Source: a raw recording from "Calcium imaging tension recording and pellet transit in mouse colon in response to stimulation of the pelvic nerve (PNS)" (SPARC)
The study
The authors stimulate the pelvic nerve of colons excised from adult mice and examine colonic motility using calcium imaging, tension recording and pellet transit. The colon is flushed of its contents and perfused with oxygenated Krebs-Ringer solution at 35 degrees. It is part of a larger mapping of the colonic nervous system.

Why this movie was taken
It is one of many recordings from the middle colon, made in separate mouse lines to image cholinergic neurons, nitrergic neurons or interstitial cells of Cajal (ICC). Here GCaMP6f is in nitrergic (nNOS) myenteric neurons; grey is GCaMP, brighter when calcium rises. Single widefield view; the file name gives 20X. Stimulation is 20 Hz for 10 s; its onset is not clearly given. The 479 frames are each the mean of 5 originals, about 0.25 s apart, over about 120 s if .05 in the name means seconds per original frame. Averaging can blur fast events. Scale is uncertain. Contrast is fixed throughout (gamma 0.8); movement, focus changes and bleaching are uncorrected, so brightness changes need not mean calcium changes. The recording was not chosen for its content and may be uneventful.

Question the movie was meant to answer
Do calcium signals in nitrergic myenteric neurons, or the position of the tissue, change during the recording with pelvic nerve stimulation, and if so when and where?

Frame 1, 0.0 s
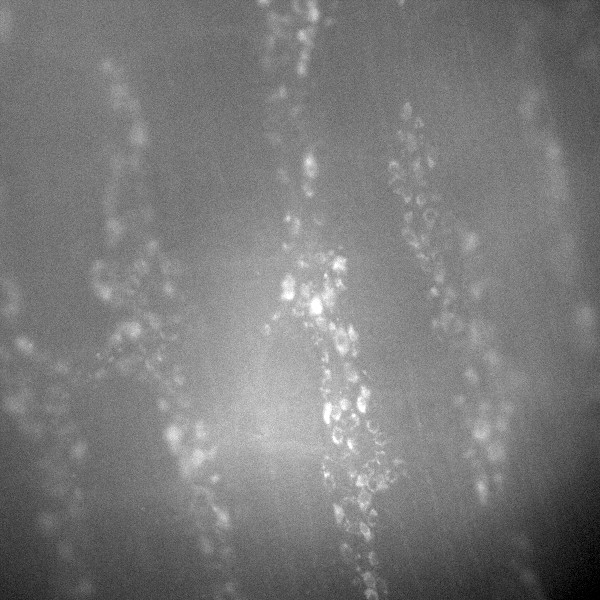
The nitrergic neurons of the myenteric plexus lie in ganglia between the circular and longitudinal muscle layers, here forming several elongated, roughly parallel strips that probably run around the gut's circumference, as colonic ganglia usually do. From other work, most nNOS neurons are inhibitory motor neurons whose nitric oxide relaxes muscle directly and through ICC and PDGFRα-positive cells; others are descending interneurons. Together they restrain the muscle and shape relaxation ahead of moving contents. The pelvic nerve carries parasympathetic fibres that can excite enteric neurons, largely through nicotinic receptors, so 20 Hz stimulation tests whether this input recruits nitrergic neurons directly, through interneurons, or secondarily through muscle movement.

The plexus is intact, with somata packed along the central ganglion and its neighbours. Many central cells appear as rings because GCaMP6f fills the cytoplasm and is largely excluded from the nucleus. A few somata at the junction and farther along the central strip are much brighter than adjacent cells; they may have higher calcium, but stronger expression, or calcium overload in stressed cells, would look the same in one frame. The outer ganglia are blurred, probably because the wall curves out of focus, so their neurons are harder to judge. This frame is the reference for both activity and movement.

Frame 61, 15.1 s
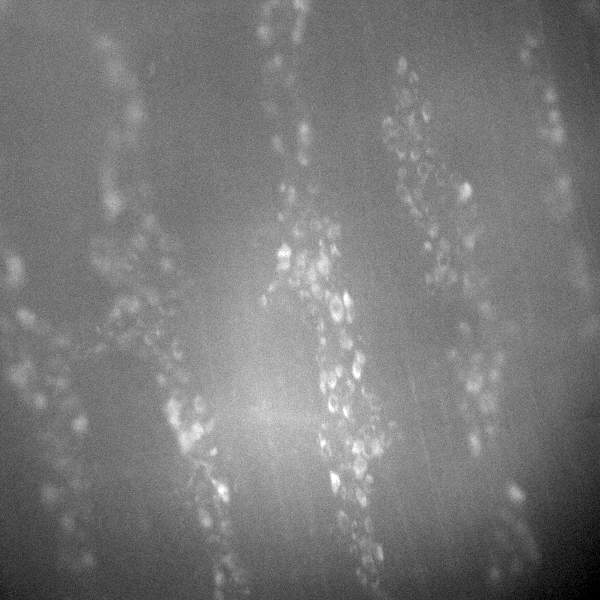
The muscle wall is moving the plexus while a minority of nitrergic neurons produce brief, repeated calcium rises. The central ganglion slides a short way along its own axis by about 7 s, returns, overshoots by 12.6 s, then is pulled strongly the first way by 15.1 s. In that last pull the ganglia on one flank travel over twice as far as those on the other, without clear rotation or shortening of the central strip, so the wall is shearing. A swing of about 11-12 s would fit rhythmic muscle contraction, perhaps ICC-paced, although phasic movements reported for mouse colon are about twice as frequent (PMC11937701).

The brightest soma at the junction fades between 3 and 5 s and, apart from a small rise near 10 s, stays dim; the outer pair beside it, the cell by the large ring and a lower soma flicker repeatedly. This favours changing calcium over the fixed high expression or lasting overload considered earlier. In the neighbouring ganglion one soma brightens by 2.5 s, dims, and brightens again at 15 s. Perhaps a quarter of central cells take part, each in its own time, so this looks like ongoing activity rather than a response to the pelvic nerve.

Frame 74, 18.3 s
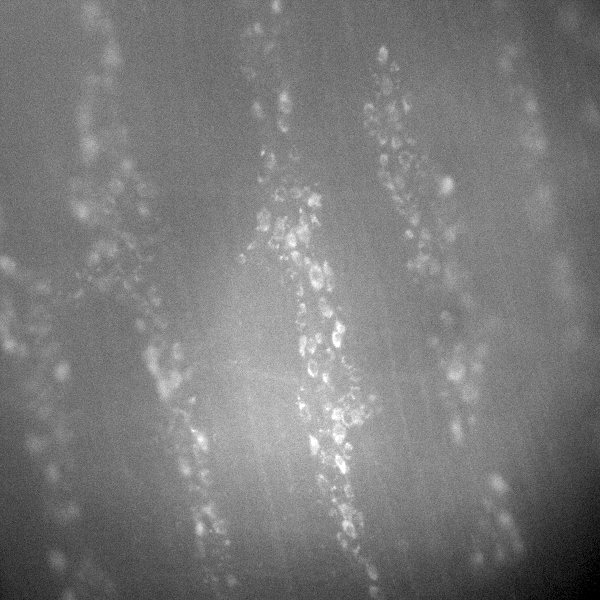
Individual nitrergic neurons fire brief, unsynchronised calcium events while the muscle keeps shearing the plexus. One soma on the edge of the central ganglion brightens between 15.1 and 15.6 s, stays bright to 16.6 s and fades by about 17.3 s, while adjacent cells do not follow. This is a likely calcium rise from a short burst of spikes. The cell beside the large ring-shaped soma also dims after 16.6 s, as does the bright pair at the junction, which argues against fixed high expression there. In the neighbouring ganglion, a soma dims and recovers by 17.3-18.3 s, probably the repeatedly active cell noted earlier.

The wall shifts progressively. All ganglia move sideways by a similar amount, but one flank travels several times farther along the ganglion axis than the other, so the shear is stronger than before. Somata also look sharper by 18.3 s, so some brightening could be focus. Ongoing synaptic drive or stretch could cause these scattered events; a synchronous pelvic-evoked response is still not evident.

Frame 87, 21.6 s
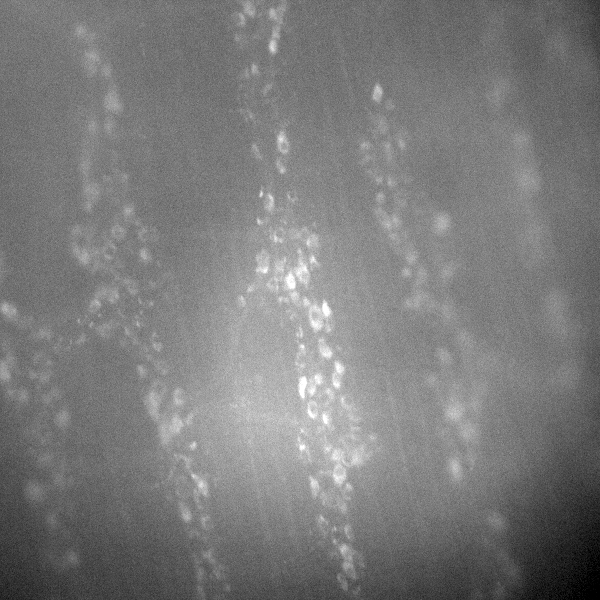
A small group of nitrergic neurons in the central ganglion becomes active almost together. Between 19.3 and 20.1 s, a soma at the junction, the cell beside the large ring-shaped soma and one on the ganglion edge brighten. The edge cell stays bright to 21.6 s and the junction cell fades slightly, while the cell beside the ring dims at 20.6 s and brightens again, probably a second burst. Sharp neighbours do not follow, and several somata farther along the strip dim, so focus alone cannot explain this. Shared synaptic input is plausible, from pelvic fibres or interneurons, but stretch could also recruit them. In the neighbouring ganglion, a soma peaks at 18.8 s and then fades.

The whole plexus meanwhile slides along the ganglion axis, steadily from 19.3 s and by similar amounts on both flanks, so bulk displacement now outweighs shear. One flank sharpens as the other blurs, suggesting that contraction also tilts the wall; dimming on the blurred side is therefore not evidence of falling calcium.

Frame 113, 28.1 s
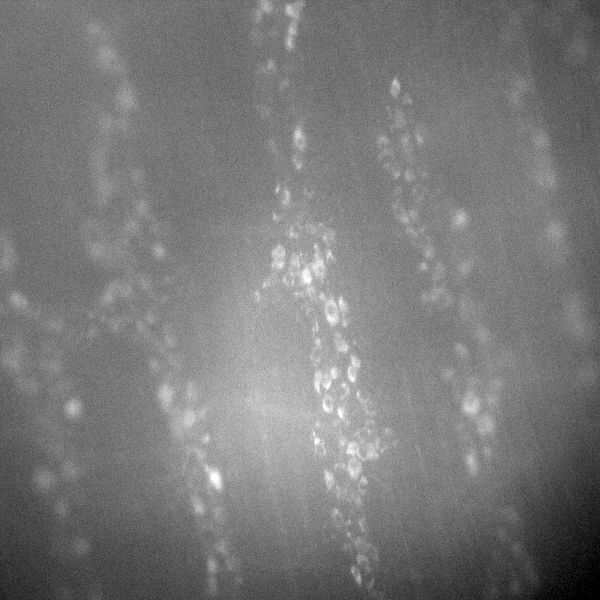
Part of the group of nitrergic neurons active at 20 s quietens, while activity passes to other single cells. The junction soma stays bright throughout, so its calcium probably remains raised by repeated firing. The cell beside the large ring-shaped soma dips by 23.8 s and flares again at 24.3-25 s; the ganglion-edge cell fades by 23.8 s, partly recovers at 24.5-26 s, then fades again. A soma across the junction brightens at 24.5-26 s and fades. In the neighbouring ganglion, one soma brightens at 24.4 s and again at 27-28 s, although cells around it blur, so calcium rises are more likely than focus. An outer soma on that flank brightens at 28.1 s, also against the blur. Staggered timing fits ongoing firing with local synaptic input better than one synchronous volley.

The axial slide slows by 23.8-24.9 s, then reverses and slightly overshoots its 21.6 s position, probably as contraction relaxes. From about 24.9 s, all ganglia also shift sideways by similar amounts. If the ganglia run circumferentially, this is movement along the gut, perhaps from longitudinal muscle or distant contraction.

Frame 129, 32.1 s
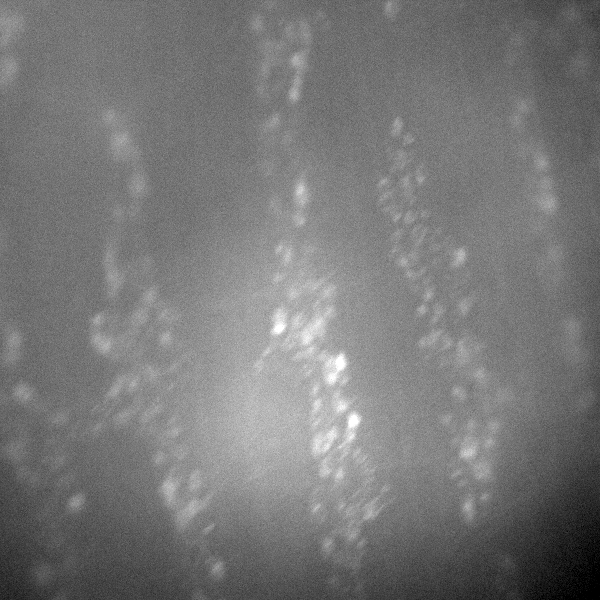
The muscle wall launches its fastest movement so far, and a few nitrergic neurons become active around its start. In the published version of this kind of experiment the 20 Hz, 10 s pelvic train is given 30 s into a two-minute recording (PMC11937701). This slide gathers speed just after 30 s, so it may be the first sign of the evoked contraction. The wall was already turning at about 29.5 s, in step with its earlier swings; what is new is the speed, over one and a half times the earlier maximum, and a sideways movement that reverses at about 31.5 s. One flank travels over twice as far along the ganglion axis as the other, so strong shear returns.

An edge cell of the central ganglion brightens by 30.1 s, before the fast slide, and stays bright. The cell beside the large ring-shaped soma and one of the outer pair at the junction follow at about 32 s; motion blur should weaken their signal, so calcium rises are likely. Only the cell beside the ring was also in the group active near 20 s. In the neighbouring ganglion, the active soma dims by 29.4 s, brightens around 30.9 s and is dim again by 32.1 s. Neural drive or stretch could recruit these cells; most neurons do not join in.

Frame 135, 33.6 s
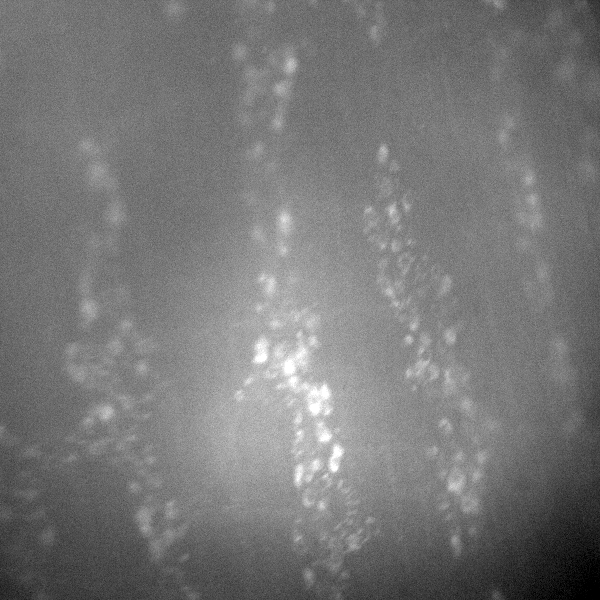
More nitrergic neurons in the central ganglion become active as the first fast slide comes to its end. The edge cell, the cell beside the large ring and the outer junction pair are bright together, and by 33.1 s they are joined by the neighbour directly beyond the edge cell, a soma on the opposite edge of the strip and, more weakly, a soma across the junction. Slowing movement and sharper focus at 33.1 s concentrate light and probably exaggerate this. Even so, the soma across the junction stays bright at 33.6 s as cells around it soften, so a calcium rise is likely there. On the flank that moved least, one upper soma that had been dim brightens abruptly at 33.1-33.4 s.

The sideways component of the slide slows by 32.9 s; the axial component continues more slowly to 33.6 s. The central and adjacent ganglia travel together, with the outermost ganglion on the far flank lagging at roughly half that distance. If the pelvic train began at 30 s as in the published protocol (PMC11937701), this recruitment falls within it. It could then reflect pelvic drive through the plexus or stretch by the contracting wall. It is a local, partial recruitment: most neighbours still do not join in.

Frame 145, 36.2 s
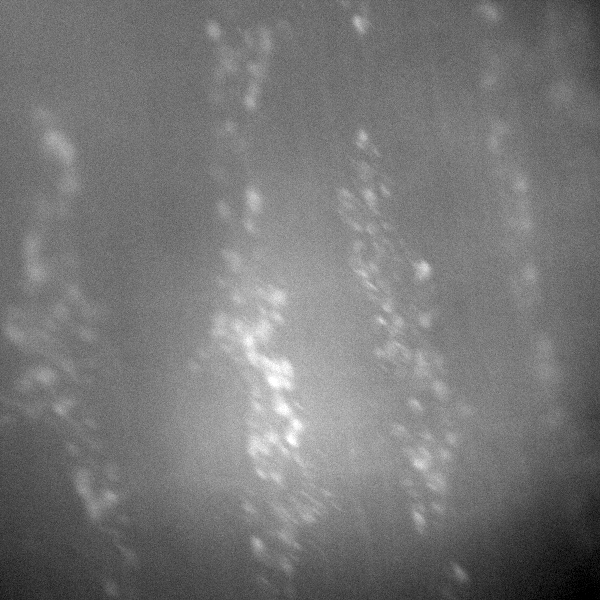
Muscle movement now dominates: the plexus nearly rests, then enters a new fast slide that carries it sideways as well as along the ganglion axis. The wall slows after 34.1 s, reverses its axial motion by 35.4 s and accelerates through 36.2 s. The ganglia on one flank travel about twice as far as those on the other, and the gaps between them widen, by about an eighth between the two flanking ganglia. If the ganglia run circumferentially, the wall is being stretched along the gut, perhaps by a contraction beyond the leading flank, although tilt could contribute. Given a pelvic train at 30 s (PMC11937701), this is probably the evoked contraction reaching this part of the colon.

The soma across the junction dims by 34.4 s while its neighbours stay sharp, so its calcium probably falls after the late recruitment. The edge cell and the cell beside the large ring also fade slowly from about 33.5 s, but defocus from 34.9 s, then motion streaking, make their decay hard to judge. On the flank that travels less, one soma brightens between 35.6 and 36.2 s despite streaking nearby, a likely calcium rise, and an upper soma in the same ganglion also flares by 36.2 s. Stretch or local synaptic input could drive them.

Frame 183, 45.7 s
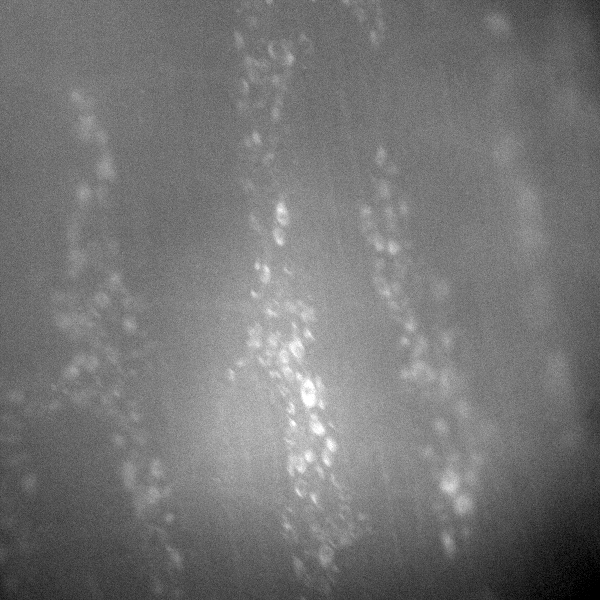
Most of the recurrently active nitrergic neurons in the central ganglion fall quiet during the largest sideways excursion so far. The cell beside the large ring-shaped soma, the outer junction pair and the inner junction soma are still bright between 38 and 40 s. From about 40.5 s almost none of these cells produces a new calcium rise, although rings are sharp at 40.9-43 s, so defocus does not explain it. About three adjoining somata on the opposite edge shine strongly at 40.9 s; the outermost fades first, the innermost lasts to about 44.5 s, and all are much dimmer by 45.7 s. A soma in one flanking ganglion peaks at 40.9 s, and one on the other flank stays bright despite blur. In spontaneous neurogenic contractions of mouse colon about half of nitrergic neurons switch off and others switch on (PMC11937701); this pattern resembles that.

The sideways slide is furthest at about 38 s, with the flanking ganglia nearly a fifth farther apart than at rest, pauses, then reverses. The axial motion reverses near 40 s and by 45.7 s has passed its 36.2 s position. Stretch along the gut suggests pull from a distant contraction. A pelvic-evoked contraction about 10 s after stimulation would fit, if the train began at 30 s.

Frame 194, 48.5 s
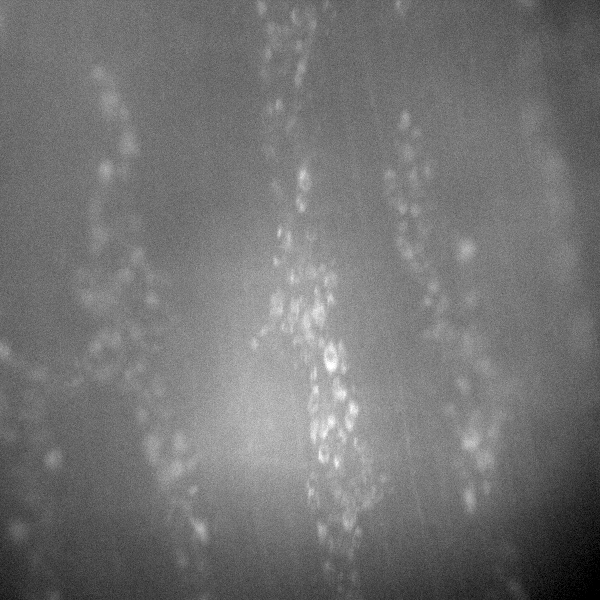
The central ganglion's nitrergic neurons stay quiet while the muscle wall turns from a sideways drift into a fast axial slide. The outer junction pair, the cell beside the large ring and the lower somata that flickered repeatedly before show no new rise, even when the junction is sharp near 46.5 s. The ganglia first move sideways together, with little net axial travel until about 47.2 s. The sideways drift then slows as axial movement accelerates through 48.5 s. One flank travels roughly a quarter to a third less than the central ganglion, and the other slightly more, so shear is modest. The wall is still returning from its large sideways excursion, probably as the pull from a distant contraction eases.

Activity is confined mainly to the flanks. In the ganglion on the further-travelling flank, an outlying soma brightens from about 48 s and stands out at 48.5 s, while its neighbours blur: a likely calcium rise. Two somata near the lower end of the opposite flank brighten at the same time. That cells on both sides rise together while the centre is silent suggests a shared neural drive or stretch acting on selected cells, not recruitment of all nitrergic neurons.

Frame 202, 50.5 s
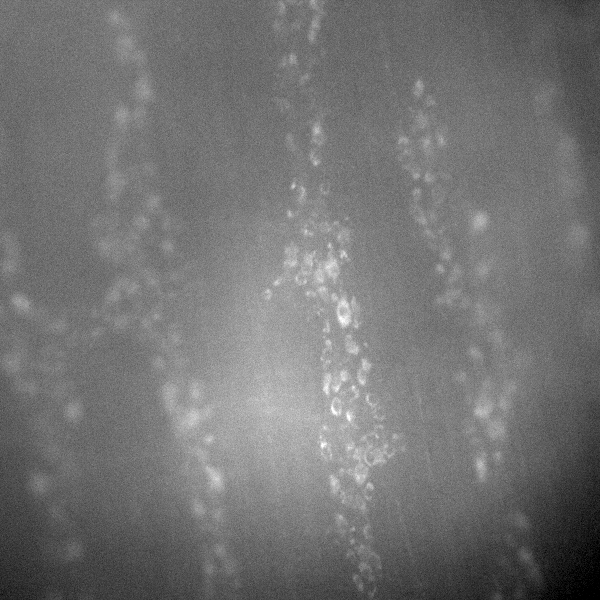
Calcium rises and falls within about a second in a few nitrergic neurons while most of the central ganglion remains quiet. The outlying flank soma flagged at 48.5 s peaks at 48.7-49 s, is dim at 49.7 s and is bright again at 50.2 s, so it probably fires two bursts. An isolated soma on the opposite flank dims and recovers at nearly the same times, which favours a shared drive over coincidence. On the edge of the central ganglion that faces that opposite flank, another soma flares at 49.2-49.5 s and fades by 50.5 s even though the strip sharpens, so focus cannot explain its fall. More central cells resolve as rings by 50.5 s, but these sharp rings hold steady, which means the earlier flickering cells really are silent.

The axial slide is fastest before about 49.2 s and nearly stops by 50.5 s. The shear changes sides: the flank that lagged before now travels slightly farther than the central ganglion, while the flank with the outlying soma travels about one-third less. Contraction or relaxation therefore reaches the two sides at different times. The few active cells resemble neurons that switch on while others are off during a neurogenic contraction (PMC11937701), though this is only an analogy.

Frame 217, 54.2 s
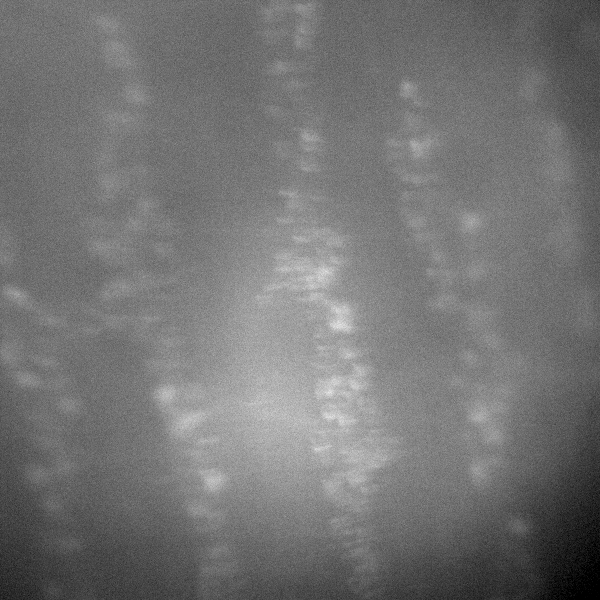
The central ganglion's usual cells stay silent in sharp focus while the wall is almost still, so neither movement nor blur explains their pause. The main exception is the edge soma that flared at 49.2 s: it shines again at 52.0-53.0 s and dims by 53.7 s. A soma on the opposite edge brightens slightly from 53 s. In one flanking ganglion, an outlying soma is brighter near 51.5-52 s and fades by 53.0 s. In the ganglion beside the central strip on the other side, a lower soma peaks at 51.7 s and declines, then an upper one brightens by 53.0 s and still stands out at 54.2 s despite streaking. Firing in a few cells and silence in the rest suggests that part of the nitrergic population is inhibited or has lost its drive while another part is active, as described for neurogenic contractions (PMC11937701).

All ganglia drift sideways together until about 53 s, pause, then jump back quickly by 54.2 s, with a smaller axial shift. If the ganglia run circumferentially, this is movement along the gut, perhaps longitudinal muscle shortening or release, or a pull from distant contraction. The streaking at 54.2 s hides any calcium change in most cells.

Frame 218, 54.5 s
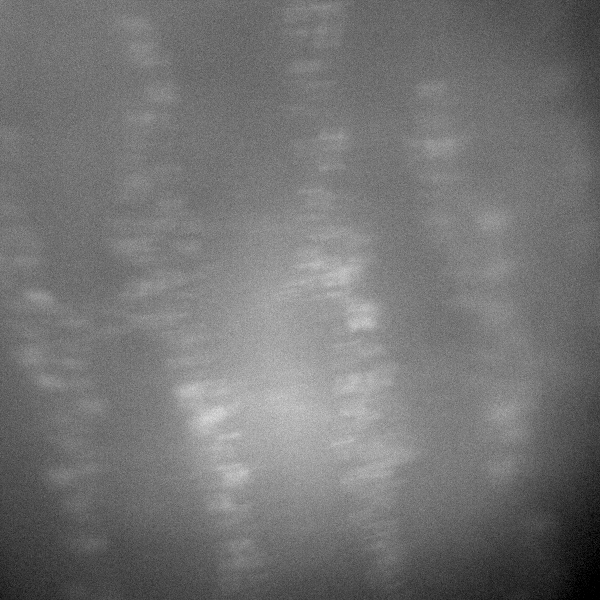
The muscle wall carries the plexus sideways as one sheet, extending the quick jump seen at 54.2 s. In about a quarter of a second the central and flanking ganglia all move a similar distance, with almost no axial travel. The step is more than twice the one before, so the movement is still gaining speed. Such uniform motion argues against the uneven local pull that probably sheared the wall earlier. It fits longitudinal muscle shortening or recoil, or a pull from distant contraction, if the ganglia run circumferentially. The direction is opposite to the slow excursion of 32-38 s, so one large contraction may pull this stretch of colon first one way and then the other.

In the ganglion beside the central strip, the elongated soma next to the recently active upper cell brightens despite the streaking, possibly a calcium rise. However, that flank also sharpens as the opposite one softens, so tilt into focus could contribute. The upper cell is smeared, and most central somata dim along the streaks, which says little about calcium.

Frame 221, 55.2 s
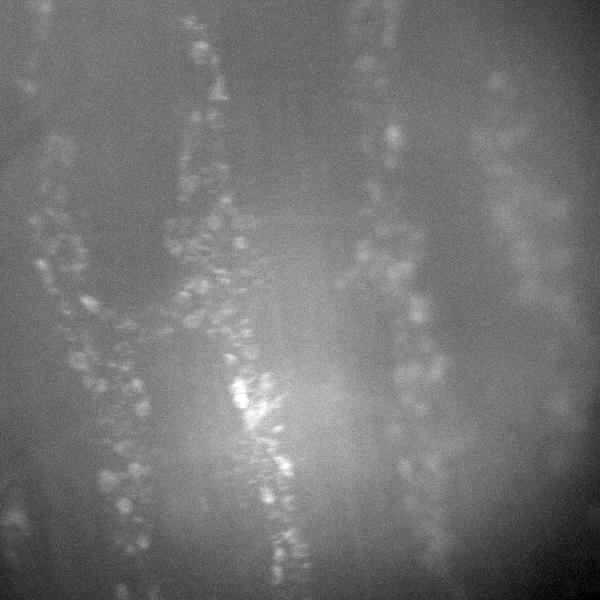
The wall's fast sideways movement is running out: after its fastest step near 54.7 s each quarter-second step is smaller than the last, down to less than half by 55.2 s, with little axial travel. The ganglia still move largely as one sheet, although the far flank beyond the central ganglion goes somewhat farther than the opposite one. A muscle contraction or recoil reaching its limit would slow like this.

In the ganglion beside the central strip, two adjoining edge somata next to the elongated soma brighten steadily and outshine it by 55.2 s, having been dimmer at 54.5 s. Their calcium probably rises, perhaps renewing the upper cell's earlier activity, but slowing also concentrates light that streaking had spread across these narrow cells. Many somata here and in the ganglion farther out sharpen together, so focus may also contribute to the elongated soma's brightening. The central strip and far flank lose streaking but stay soft, consistent with tilt, so their dimness is not evidence of falling calcium. The brightening is local to one ganglion, not a response of the whole plexus.

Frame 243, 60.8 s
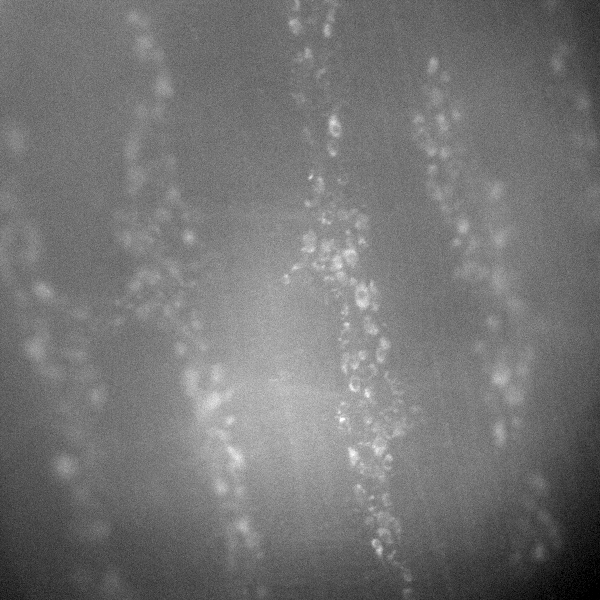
A small cluster of nitrergic neurons in the ganglion beside the central strip goes through a shared calcium event as the wall reverses direction. The two edge somata remain bright to about 57.5 s, while the elongated soma and adjoining cells brighten beside them. The edge pair fades first, from about 58 s, and by 59.0 s shows as dim rings although focus is sharpest there, so its calcium has probably fallen; a middle soma stays bright to about 60 s. The elongated soma's brightening was therefore probably not mostly focus. Shared interneuron input would fit this staggered activity. In the central ganglion, one edge soma brightens at 56-58 s, and an inner junction soma from about 58 s as focus returns, but the cell beside the large ring, the outer pair and the lower somata remain quiet when their rings sharpen after 58 s.

The plexus finishes its sideways travel near 56 s, then moves back, fastest around 58-59 s and slower by 60.8 s, with less axial motion. The ganglia, spaced somewhat wider than at rest at 56 s, draw back to nearly their resting spacing, probably as stretch along the gut is released, though wall tilt could also do this. This looks like relaxation from the large contraction.

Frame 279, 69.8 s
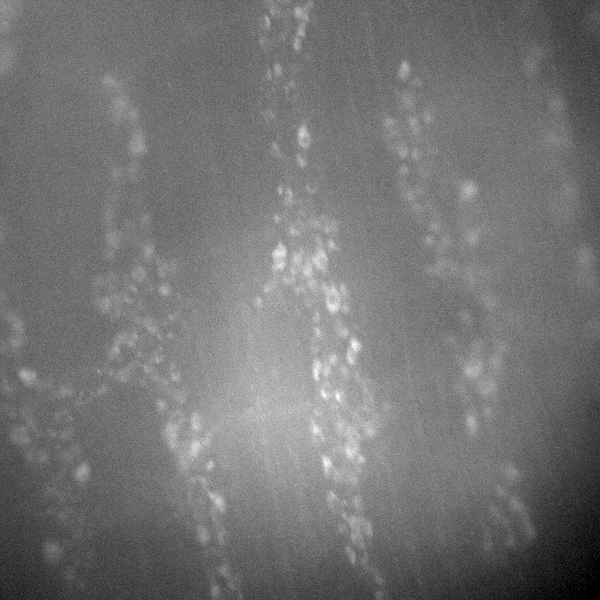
Nitrergic neurons of the central ganglion resume firing one after another, ending about 20 s in which most of the usual cells were silent. A junction soma is bright at 61.8-63.8 s and fades; a soma on the central strip's edge flares at 63.5 s, a lower soma at 65 s, and the cell beside the large ring-shaped soma at 65-67 s. Sharp neighbours do not follow, so these are likely calcium rises. Another junction soma stands out at 69.8 s. On one flank, an outlying soma is bright at 65.3 s, dims, then brightens again at 68.6-69.8 s despite softer focus. Return of scattered firing after the large sideways excursion has ended fits recovery of tonic nitrergic activity after a neurogenic contraction (PMC11937701).

The muscle wall also resumes its axial swings, now with strong shear. The central and flanking ganglia slide together along the ganglion axis, gaining speed to about 66.8 s and stalling by 68.3 s. By 69.8 s the central ganglion and the flank with the outlying soma have sprung back to near their starting level, while the nearer ganglion of the other flank returns only slightly. Contraction probably holds on that side as the rest relaxes, or a separate contraction begins there.

